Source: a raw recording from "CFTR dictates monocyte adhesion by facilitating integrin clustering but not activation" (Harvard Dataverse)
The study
The authors study how CFTR, the protein mutated in cystic fibrosis, affects monocyte adhesion. The flow-chamber recordings cover three experiment days, with or without the chemokine CCL2 and with 0, 10 or 50 µM CFTR inhibitor.

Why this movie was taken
It is one of many fields recorded to compare monocyte behaviour in the chamber across these conditions. Here CCL2 is present and cells were treated with 10 µM CFTR inhibitor (compound and timing not recorded); no addition during the movie is recorded. The paper describes a coating of P-selectin and ICAM-1. Monocyte source and shear stress are unknown. Flow direction is not recorded; it is right to left in most recordings of the study. Greyscale is transmitted light with DIC-like relief; nothing is fluorescently labelled, so integrins cannot be seen. Dark bands at top or bottom appear to be channel walls. Single panel, 512 x 512 px, about 0.97 µm per pixel (inferred); 30 raw frames, 0.1 s apart (inferred), 0 to 2.9 s. Time since perfusion began is unknown. No registration or shading correction; the whole image shifts a few pixels between 0.3 and 0.6 s, probably a stage or focus adjustment. 'Adherence' names the assay, not each cell's behaviour.

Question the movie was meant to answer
Over about 3 s, which monocytes stay in place and which move, and how?

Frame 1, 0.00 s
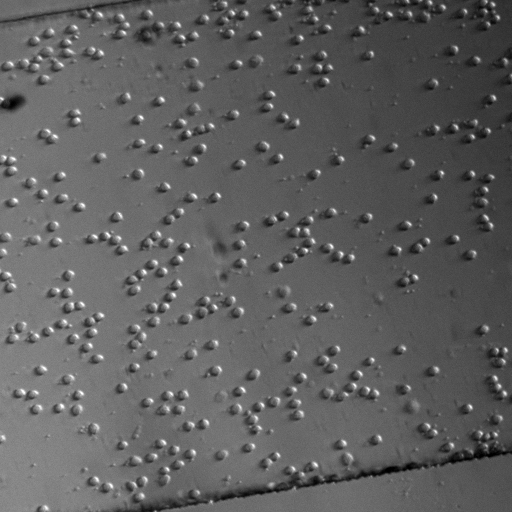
The monocytes here are being tested on the first steps of leaving the blood. A coating of P-selectin and ICAM-1 stands in for inflamed vessel wall. In other work, PSGL-1 on the monocyte forms brief bonds with P-selectin that break and re-form under flow, so the cell rolls. CCL2 acting through CCR2 then activates β2 integrins (LFA-1 and Mac-1) and gathers them into clusters, so they grip ICAM-1 and the cell arrests. Monocytes lacking CFTR reportedly still activated these integrins but clustered them poorly and adhered less (PMC13685610). This sample, treated with a CFTR inhibitor, asks how well arrest survives when the channel is partly or wholly blocked; the integrins are unlabelled, so only cell motion can report on it.

At this moment a few hundred monocytes, each roughly 10 µm across, lie between the channel walls, most sharp in one focal plane and so probably settled on or near the coating. They are round, without obvious spreading, which fits rolling, recent arrest or simple settling equally well. Many sit in pairs, short strings and clusters, perhaps because captured cells snag others. A few blurred cells lie out of that plane but are round rather than drawn out, so they are unlikely to be travelling fast. One frame cannot separate bound from slowly moving cells; displacement over the next frames will.

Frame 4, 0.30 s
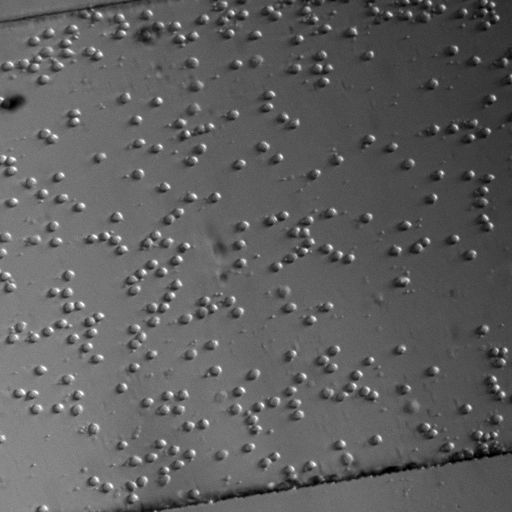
Most monocytes are holding their positions against whatever flow is present, so the coating appears to retain them, though 0.3 s is too short to separate integrin-mediated arrest from a pause between selectin bonds. A minority, about one in twenty, creep in one shared direction, consistent with being pushed by flow while bonds break and re-form. One cell near the upper wall and two near the lower wall each advance roughly 7 µm, less than a cell diameter (about 20-25 µm/s on average), while several others shift only 2 µm or so. One of those near the lower wall covers about 5 µm in the first 0.1 s and then slows. Selectin-supported rolling is the probable explanation, but rotation cannot be resolved.

In one pair in the close-up, the upstream cell stays put for 0.2 s, then lurches onto its neighbour within 0.1 s, as if a tether gave way; the neighbour barely moves and partly overlaps it.

The blurred cells stay in place, so they are probably held at another height rather than drifting.

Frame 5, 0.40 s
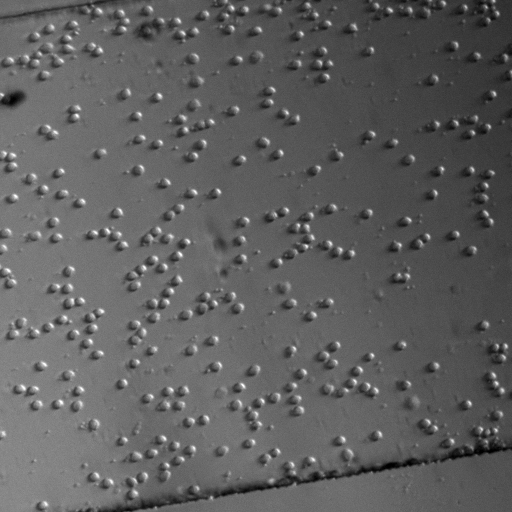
Most monocytes are still held on the coating. They shift together with the channel wall and debris, a field movement of about 4 µm rather than cells moving, and after allowing for that nearly all keep their places relative to one another. A further 0.1 s without slipping fits firm arrest or slow rolling with long selectin pauses.

The pair that overlapped in the close-up has opened into two cells lying side by side, the downstream one roughly 3 µm beyond where it would otherwise be and the other nearly in place. Either the incoming cell pushed its neighbour forward, or it slid past; the overlap hides which. Both fit weak, renewable bonds rather than a firm integrin grip on the cell that moved.

At the upper wall, one monocyte pulls away from a touching neighbour: its image lies about 4 µm downstream and is dim and smeared while the neighbour stays sharp and still, so it appears to be caught mid-slip. Such isolated release suggests bond failure under individual cells, probably at P-selectin.

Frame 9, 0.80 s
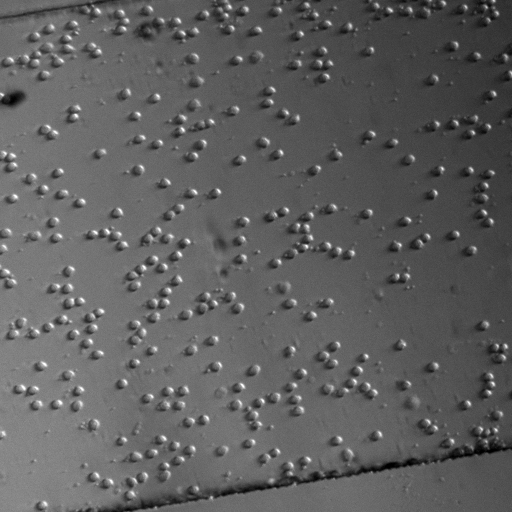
Most monocytes remain held on the coating, while a minority advance by isolated slips in the same direction, along the channel walls and presumably downstream. The longest is at the upper wall: the cell smeared at 0.40 s is about 27 µm further on by 0.50 s, having passed one held monocyte, and is stopped among others that stay nearly still. By 0.80 s a cell in that cluster sits roughly 10 µm further along, either the newcomer squeezing through or a neighbour it nudged loose. In a three-cell string toward the lower wall, the lowest cell travels about 12 µm, mostly by 0.60 s (50-60 µm/s at its fastest), then nearly stops beside its neighbours, which themselves advance around 3 µm. Another monocyte waits until 0.60 s, steps about 5 µm with a smeared image at 0.70 s, and slows. Several others gain 3-6 µm.

This hold, slip and hold sequence fits P-selectin bonds failing under load and new bonds catching the cell again, perhaps helped by contact with neighbours. Cells beside the movers often stay put, so bond strength probably varies from cell to cell. The stationary majority could be integrin-arrested or merely between slips; 0.8 s cannot decide, and without untreated cells neither behaviour can be credited to the inhibitor.

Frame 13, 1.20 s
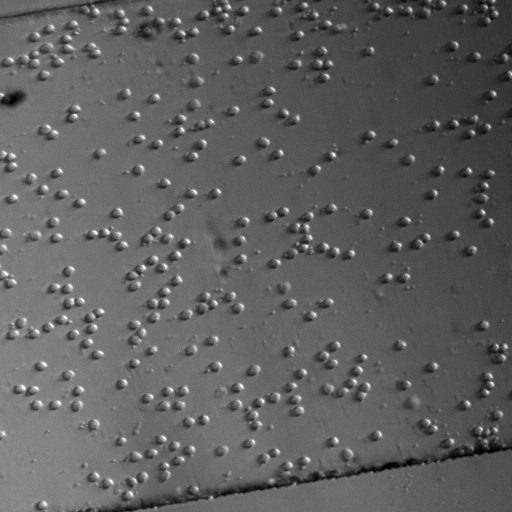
Most monocytes stay held on the coating, while the mobile minority keeps slipping the same way along the channel walls, each cell on its own schedule. The sharpest slip is in a group toward the lower wall. One cell holds until 1.00 s, is smeared across its old and new positions at 1.10 s, and by 1.20 s rests against a neighbour that has not moved. It covers about 11 µm, probably mostly within 0.1 s (around 100 µm/s). This fits a load-bearing tether giving way and other bonds, or contact, taking over; in neutrophils rolling on P-selectin at high shear, breakage of a single tether makes the cell jump forward (PMC4928115). No tether is visible here.

In a touching pair, the leading monocyte instead speeds up gradually, pulling about 7 µm clear mostly after 1.00 s, while its partner stays put; contact alone did not hold it. A third, near the upper wall, is blurred and about 7 µm along at 1.20 s, apparently caught mid-slip. Others creep only 3-5 µm, more like slow rolling.

Longer holding makes integrin arrest of the majority more plausible, but does not prove it.

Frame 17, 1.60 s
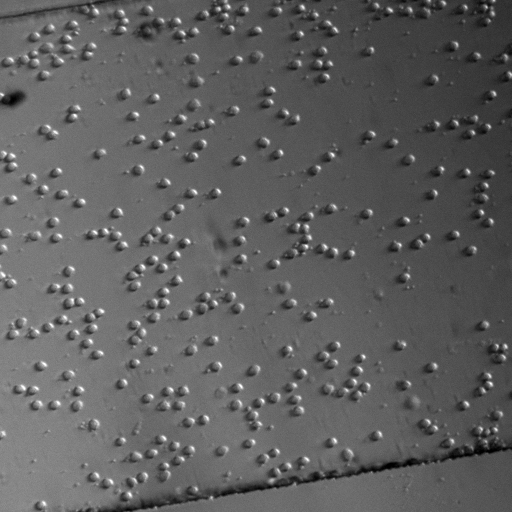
One monocyte now loses its hold completely. The leading cell of the separating pair creeps about 6 µm further by 1.40 s, then lets go during the 1.50 s frame, which catches both its fading image and a long faint streak on its downstream side; at 1.60 s the streak runs on to the edge of the field. Its former partner stays put. The freed cell covers more than 250 µm in 0.1 s (about 2.6 mm/s), so its last bonds probably failed without replacement. Gradual acceleration before release suggests weakening selectin support rather than a firm integrin grip.

A similar streak, probably an unbound monocyte, enters and crosses the field between 1.30 and 1.50 s at the same speed without being captured. Both travel the way the slipping cells move, which shows that direction is downstream and that the held cells resist a fast stream.

Other slips end in recapture. A monocyte in the upper half holds to 1.40 s and rests about 9 µm along, beside another cell, by 1.50 s; the blurred cell near the upper wall also settles against a neighbour. Such slips are more than ten times slower than free flight, so these cells either kept some bonds or were free for only milliseconds. Most monocytes still hold, and integrin arrest remains plausible but unproven.

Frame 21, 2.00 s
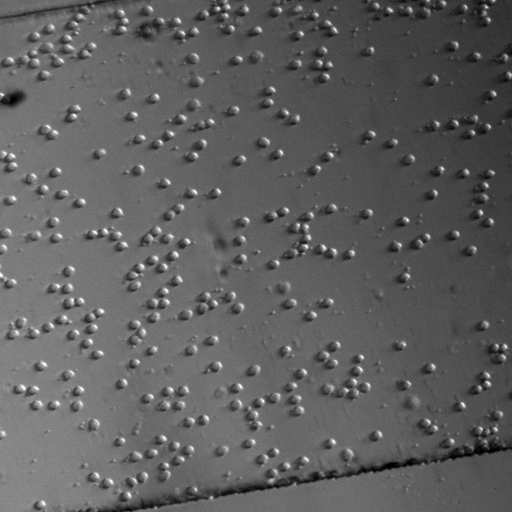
Slow creep dominates this interval, among fewer than a tenth of the monocytes. In a three-cell string toward the lower wall, the leading monocyte moves steadily about 3 µm downstream (roughly 7 µm/s) without a pause or lurch, drawing slightly away from neighbours that advance only 1-2 µm. A single monocyte nearby moves about 3.6 µm (9 µm/s), so this motion does not need contact with other cells. Both fit rolling on P-selectin, with bonds at the trailing edge breaking about as fast as new ones form ahead, although rotation is still not visible. Several others gain only 2-3 µm.

One larger slip occurs near the upper wall: a monocyte leaves the cell it sat beside after 1.90 s and by 2.00 s lies about 15 µm along, next to other cells. At roughly 150 µm/s it is far slower than an unbound cell, so some bonds, contact or very quick recapture must have checked it.

Most monocytes have still not moved relative to the walls. Two seconds of holding beside rolling cells strengthens the case for integrin arrest, but long-lived selectin tethers remain possible, and the effect of the inhibitor cannot be judged here.

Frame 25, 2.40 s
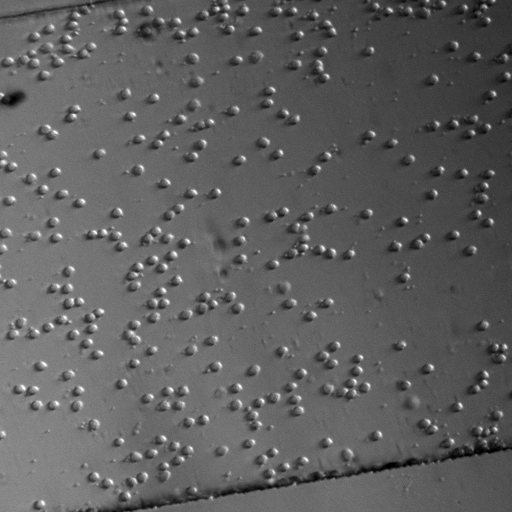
Release and rapid recapture return alongside slow creep, while most monocytes still hold. In the lower half of the channel, one monocyte in a tight group stays put until 2.10 s, jumps about 9 µm past its neighbour by 2.20 s (roughly 90 µm/s), then slides another 3-4 µm by 2.40 s. Being caught and then yielding again argues that its new bonds are short-lived, as expected for P-selectin, rather than integrin arrest. In the upper part of the channel, another monocyte leaves its partner and stops about 12 µm away, wedged between two cells that stay put, so a neighbour may have blocked or caught it. In a cluster near mid-channel, one monocyte fades at 2.40 s with a short faint streak downstream of it, so it appears to be letting go.

Single monocytes elsewhere creep about 3 µm (7 µm/s), consistent with slow rolling, and the leading cell of the string toward the lower wall now moves more slowly, perhaps gaining bonds. Neighbours a cell diameter apart thus behave very differently, which suggests cell-to-cell or local coating differences in adhesion.

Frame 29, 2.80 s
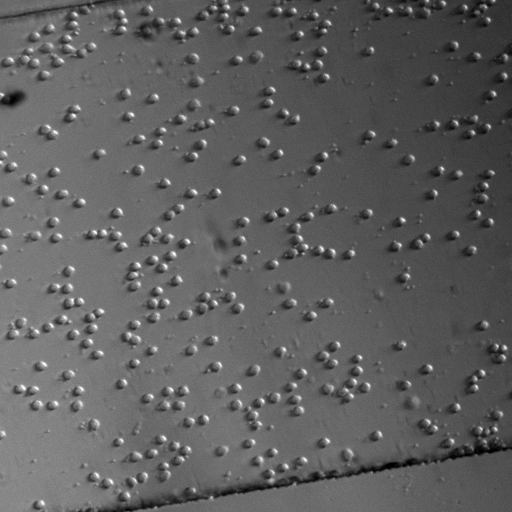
A second monocyte escapes into the stream. In the mid-channel cluster, the cell that was fading at 2.40 s is gone by 2.50 s, when a faint streak runs about 200 µm downstream from its place; as it leaves, a touching neighbour jumps about 5-6 µm and then slows again. The two may have been supporting each other, or the departing cell may have dragged its neighbour, but one coincidence cannot show which. Another streak, probably an unbound cell, then enters and crosses the field at 2.60-2.70 s (at least 2.6 mm/s), passing close by without being caught.

Other slips end on the coating. In the upper half, one cell leaves its overlapping partner after 2.50 s and by 2.70 s rests in the gap between two cells, roughly 11 µm along. Near the upper wall another slips about 9 µm around a held cell, mostly between 2.60 and 2.80 s. In the right-hand trio of the close-up, the middle monocyte moves roughly 9 µm, about half of it in the first 0.1 s, then slows while its neighbours shift only 1-3 µm. This braking fits replacement P-selectin bonds taking up load, possibly helped by contact.

Other monocytes creep 3-6 µm, like slow rolling. Most have now held for nearly 3 s, which favours integrin arrest without proving it; the inhibitor's effect needs control fields.

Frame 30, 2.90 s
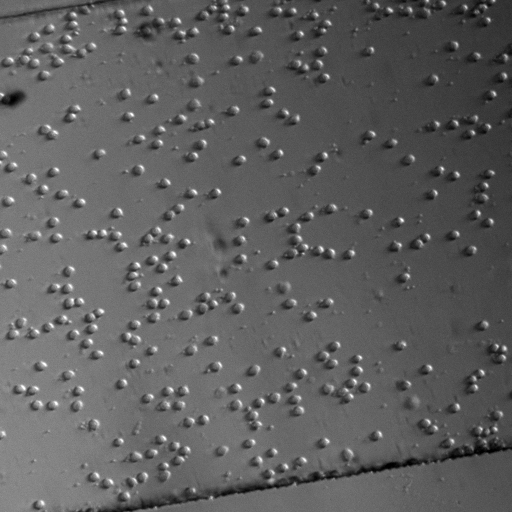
Over this last 0.1 s nearly all monocytes keep their hold, while a few give way slightly in the downstream direction. The fastest, in the upper half of the channel, advances about 2.4 µm (roughly 24 µm/s) toward a neighbour that stays in place. It has been speeding up since 2.50 s, each step longer than the last, so its selectin support is probably weakening rather than braking it. The monocyte lodged in the gap in the upper group and a solitary cell nearby shift only about 1-1.5 µm, so contact is not needed for such creep.

Across the movie, then, about five in six monocytes hold throughout, and the rest creep or slip and are usually recaptured; two escaped into the stream. That fits arrested and selectin-tethered cells sharing the coating, but integrin engagement remains inferred, and this field alone cannot show what CCL2 or the CFTR inhibitor contributes.

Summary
Monocytes leave the blood by rolling on selectins, then arresting when chemokine signals activate and cluster integrins. Here P-selectin and ICAM-1 stand in for inflamed vessel wall, with CCL2 as the signal and 10 µM CFTR inhibitor applied. Of about 300 monocytes followed throughout, five in six hold position from 0 to 2.9 s, apart from one whole-field shift between 0.3 and 0.4 s. The rest move downstream. Some creep at about 1-10 µm/s; others hold, slip about a cell diameter within 0.1-0.2 s, then stop, as near 1.1, 1.5, 2.0 and 2.2 s. Many stop beside a neighbour. Two monocytes let go completely, near 1.5 and 2.4-2.5 s, and leave as faint streaks at about 2.6 mm/s in the later case of each full frame; two further streaks, probably unbound cells, cross without being caught. This fits P-selectin bonds breaking and re-forming in the movers, with integrin arrest in the holders.

Same-day fields support that reading. Two others with CCL2 and 10 µM inhibitor hold 77% and 86% of cells, whereas two with neither CCL2 nor inhibitor hold only 17-19% of fewer cells, and most creep about 7 µm in 2.9 s. One field with CCL2 and 50 µM inhibitor holds 27%. Firm holding therefore goes with CCL2 and appears to fail at the higher dose, as expected if CFTR supports integrin clustering (PMC13685610). These are few fields, no CCL2 field without inhibitor was examined, and neither receptor is visible.

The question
The movie answers this largely. It clearly separates holders from movers: between 0.40 and 2.90 s most monocytes keep their places relative to the walls, while the movers creep, slip and stop, or rarely escape. Creep shows best in isolated cells toward the lower wall from 0.40 to 2.90 s; slips need the frames around 0.4-0.5, 1.0-1.2, 1.4-1.5, 1.9-2.0 and 2.1-2.2 s; the escapes lie at 1.40-1.60 and 2.40-2.60 s. How they move is less certain: rotation is unresolved, so rolling is inferred, and unbound cells appear only as faint streaks. Three seconds in this field alone cannot distinguish arrest from long-lived tethers.

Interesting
Slips are far slower than free flight: about 100-300 µm/s against about 2.6 mm/s. A slipping cell was therefore either still tethered or free for only milliseconds before recapture. Confidence is high for the speeds, moderate for the reading; faster imaging with a membrane label would show whether tethers persist.

Moving monocytes can pass a neighbour without dislodging it. In the trio in the upper channel, one cell slides past its neighbour between 1.60 and 2.90 s, and the neighbour stays put. The held cell may be more firmly bound. Confidence is moderate; tracking many collisions, with and without integrin-blocking antibodies, would test it.

Slips often end beside another monocyte, suggesting that neighbours help capture, by adhesion (perhaps PSGL-1 to L-selectin), blocking or slowed local flow. Confidence is low to moderate, because crowding makes chance contacts common. Compare stopping positions with randomised ones, vary cell density and block L-selectin.

